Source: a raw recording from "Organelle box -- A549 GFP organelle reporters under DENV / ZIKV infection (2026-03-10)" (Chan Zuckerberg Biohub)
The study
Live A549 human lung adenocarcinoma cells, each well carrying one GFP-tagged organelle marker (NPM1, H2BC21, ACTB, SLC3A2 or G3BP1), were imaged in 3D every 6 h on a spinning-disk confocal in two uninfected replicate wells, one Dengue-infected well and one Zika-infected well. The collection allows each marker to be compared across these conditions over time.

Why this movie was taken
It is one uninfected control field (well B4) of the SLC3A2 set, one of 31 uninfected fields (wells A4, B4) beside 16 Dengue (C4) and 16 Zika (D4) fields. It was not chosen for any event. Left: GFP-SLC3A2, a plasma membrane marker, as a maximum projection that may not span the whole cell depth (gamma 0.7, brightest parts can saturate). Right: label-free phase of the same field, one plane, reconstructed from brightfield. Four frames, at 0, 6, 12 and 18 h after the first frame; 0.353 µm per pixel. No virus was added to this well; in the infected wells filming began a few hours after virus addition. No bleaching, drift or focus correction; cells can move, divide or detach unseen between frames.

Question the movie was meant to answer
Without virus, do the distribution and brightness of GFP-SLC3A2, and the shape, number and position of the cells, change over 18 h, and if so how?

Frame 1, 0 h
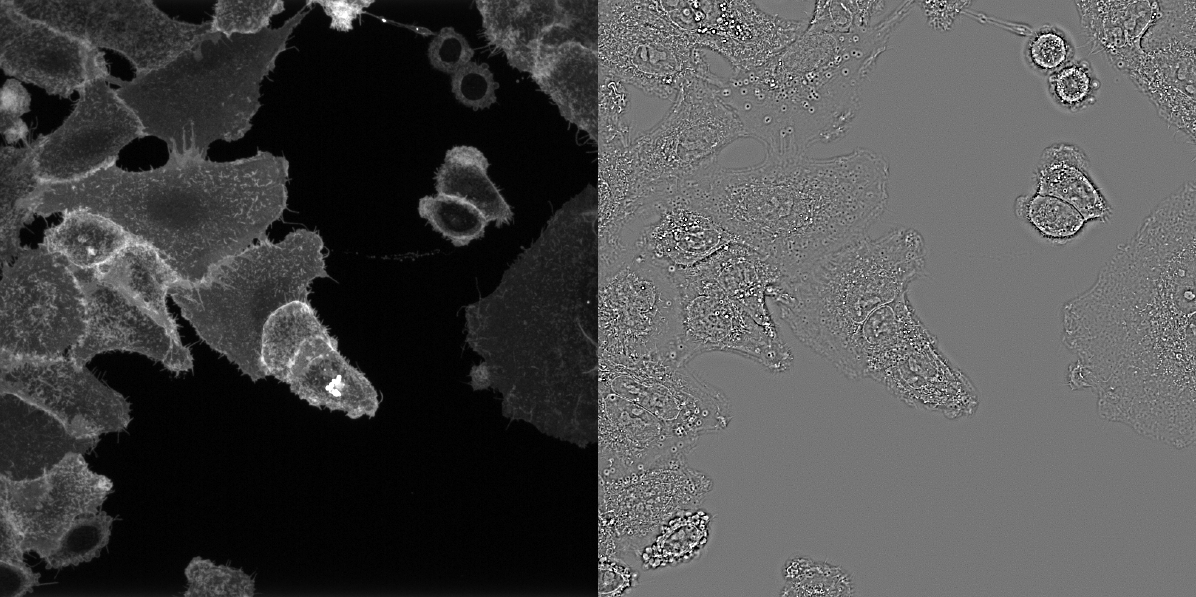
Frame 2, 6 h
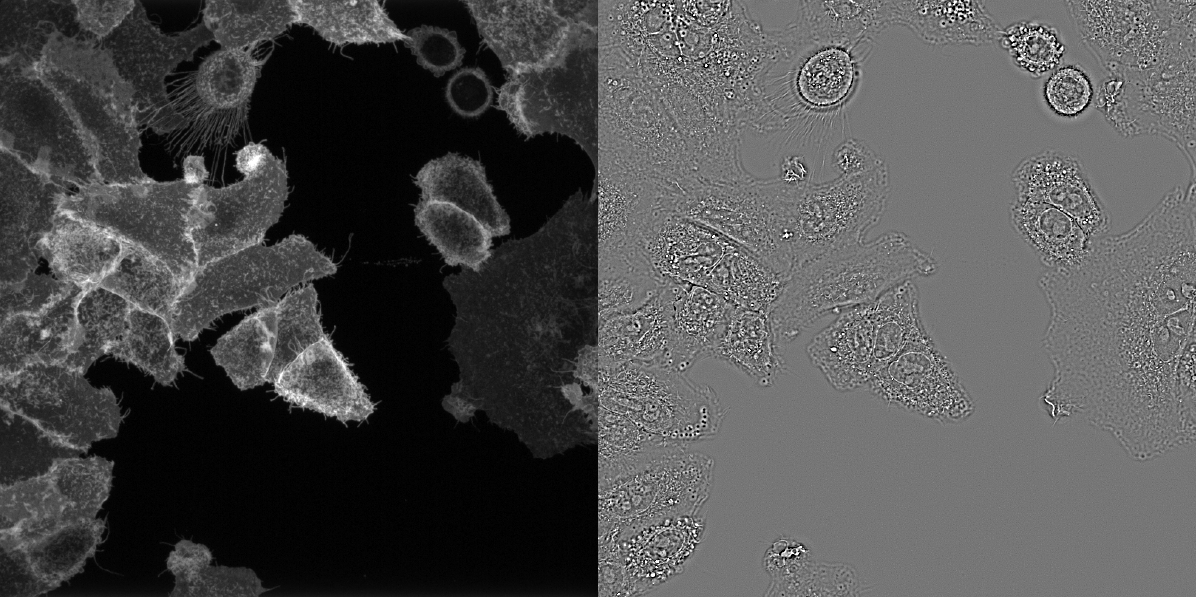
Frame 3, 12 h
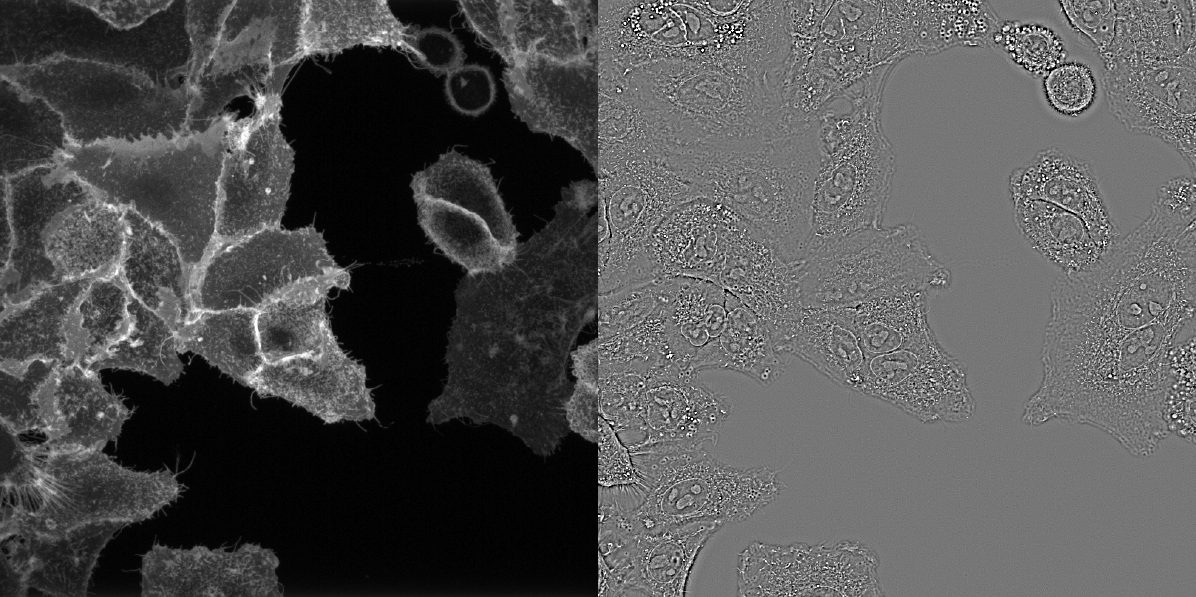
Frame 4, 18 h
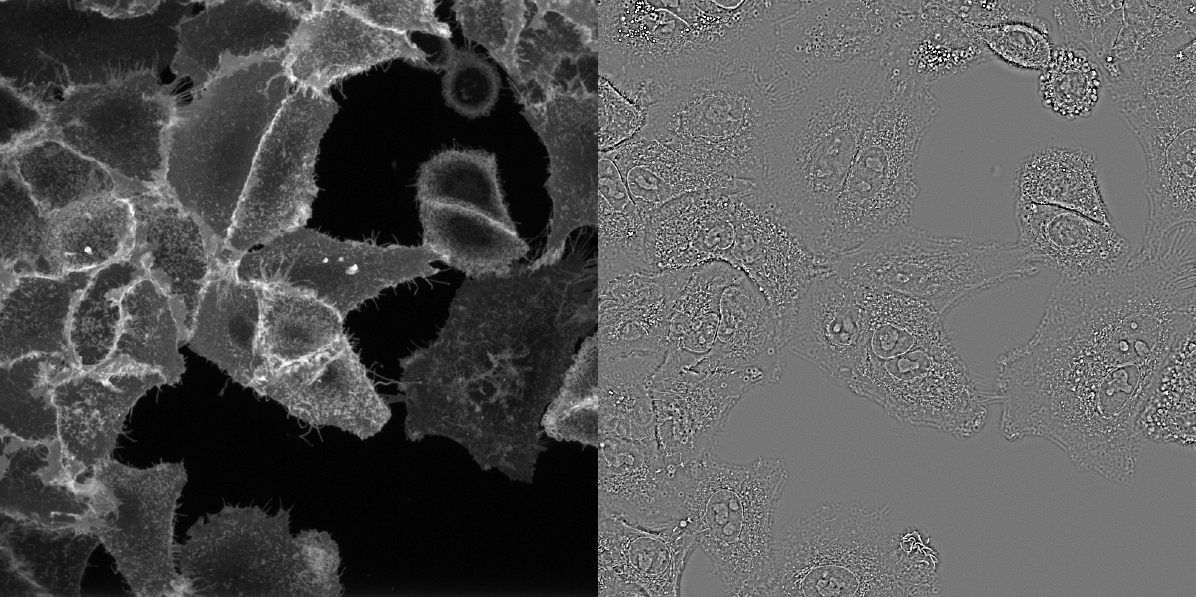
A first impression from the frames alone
A dotted GFP-SLC3A2 track persists for at least 12 h before a cell extends along roughly its path. The frames show a faint row of GFP dots on cell-free substrate at 0, 6 and 12 h. By 18 h a flat cell has elongated over about that path to reach the isolated pair. From other work, migrating cells leave retraction-fibre remnants and migrasomes that can carry integrins, and SLC3A2 binds β-integrins. Membrane origin is fairly likely. Guidance is speculative, because the cell could simply be moving into the only open gap.

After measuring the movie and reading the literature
Cell membrane footprint persists, then is overrun
One thin trail of membrane specks stayed fixed to the dish for at least 12 hours before a neighbouring cell spread over it, but the cell was also crossing the narrowest gap to the nearest cells, so one event cannot show that the trail guided it.

Moving cells often leave bits of their membrane glued to the surface. This field contains one such trace, and one cell later spread over it. What would prove its identity or any guidance (a second membrane label, fast filming, removal of the track) is missing.

At 0 h a faint GFP-SLC3A2 track about 37 µm long crosses bare substrate between the main patch and an isolated pair. It is two or three parallel dotted rows, with a thin thread joining its right end to the pair. The pattern correlates with itself at 0.92 from 0 to 6 h and from 6 to 12 h after a rigid shift that debris shares within 2 pixels. It fades: the core falls to 80% and 70%, and the thread-bearing end is largely lost by 6 h. Bleaching is uncorrected.

Maximum projection, gamma and compression could not create a pattern that follows stage drift. Projection does hide height, so attachment is inferred from fixity. Excerpting to 6 h steps hides how the cell entered.

Similar remnants occur in 2 of 5 other movies, one uninfected and one Dengue. In uninfected2_8 the dotted pixels at 12 h had been entirely under cell at 6 h. A cell uncovered them; a similar origin here is inference.

By 18 h a cell from the patch covers the whole track band. Against guidance, this was the shortest crossing to the pair, 20 µm at -19°; the cell axis, -10°, lies between that line and the track, -4°, and the cell is far wider than the track. Randomly placed copies of the track were fully covered in 4.8% of cases, or 9.3% matched for distance from cells. That is suggestive, but the null does not keep the geometry of a gap between two cells. DENV_0 is similarly suggestive (P 0.06, matched 0.14), uninfected2_8 shows nothing (P 0.36, matched 0.55), and neither earlier interval here shows excess entry. So 2 of 3 remnants are compatible with guidance, 1 is not, and cause is untested.

The record has no paper and mentions no tracks. Nearest in print, dotted vesicle trails that cells follow (PMC7190671), anchored membrane tracks that orient cancer cells (PMC10431708), trails used by followers (PMC9091308) and epithelial footprints (PMC8257581) are established with controls this movie lacks. CD98hc's role in integrin-dependent spreading is known (PMC3879186). Only the SLC3A2 label appears unreported, and a plasma-membrane protein is expected in plasma-membrane remnants. This is a well-resolved ordinary example; comparing tracked and untracked gaps of equal width across all fields is the useful next test.

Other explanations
1. The track steers the entering cell, about 15%. For: filopodia on the track at 12 h, near alignment, placement P 0.05-0.09 here and 0.06-0.14 in DENV_0, precedents in print. Against: no excess in 1 of 3 remnants (uninfected2_8), nor in the two earlier intervals here; shortest-gap geometry predicts the same move.
2. Return of the depositing cell or its neighbours over ground they recently held, about 15%, overlapping with either reading. For: some dots approach the patch edge at 0 h, and in DENV_0 the line reaches a cell on the right at 0 h. Against: the clear thread here is on the pair's side.
3. Exosome-type deposits rather than retraction-fibre membrane, about 10%. Not separable with one tag.
4. Camera, projection, compression or debris artefact, under 2% (see full report).
5. Live taut tether for the 6-12 h portion, about 5%. Against: the core keeps its place relative to debris while cells at both ends move. The right end at 0 h may have been a live fibre that later retracted.

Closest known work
Nearest: PMC7190671 (opened, passages). HT1080 cells deposit linear trails of CD63 puncta; cells protrude over and migrate along them (pathfinding index about 1, 186 cells). Same: dotted trail, cell advancing over it. Differs: exosome marker, and those puncta lacked the plasma-membrane marker.
PMC10431708 (opened, passages): fibroblasts leave β5-integrin-anchored membrane tracks, stable for days, which orient cancer-cell migration. Same: fixed membrane track. Differs: fibroblast source, branched network, controlled guidance tests.
PMC9091308 (opened, passages): EV-rich, hyaluronan-coated trails of MCF10CA cells used by followers. Differs: cell line, marker.
PMC8257581 (opened, passages): MDCK cells leave long-lived footprints that attract them. Differs: micropatterns, matrix component.
PMC3879186 (opened, passages): CD98hc/SLC3A2 acts in integrin-dependent spreading and migration; tracks were not mentioned in the passages read.
Not opened (listings only): PMC5674152, integrins and migrasomes; PMC12528690, footprint of dying cells.
Left as new: only the SLC3A2 label in such remnants of A549 cells; no hit named it.

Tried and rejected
Camera or compression artefact: rejected by rigid-pattern registration. Track beneath the 18 h cell: not distinguishable from membrane texture, so uninformative. The first 0 to 12 h registration failed because a cell entered the box; the masked box gave 0.89. Component-based gap measurement was invalid because cells merged; redone by position. The automatic dot-row detector also picked up cell texture and holes, so only clusters confirmed by eye are counted. Plain coverage fractions (55% against 43% in DENV_0, without drift correction; 26% against 38% in uninfected2_8) were replaced by the placement test with drift (DENV_0 measured at -6,+4 px; tested at -5,+4). Random-placement P values carry no correction for several intervals and do not preserve gap geometry.

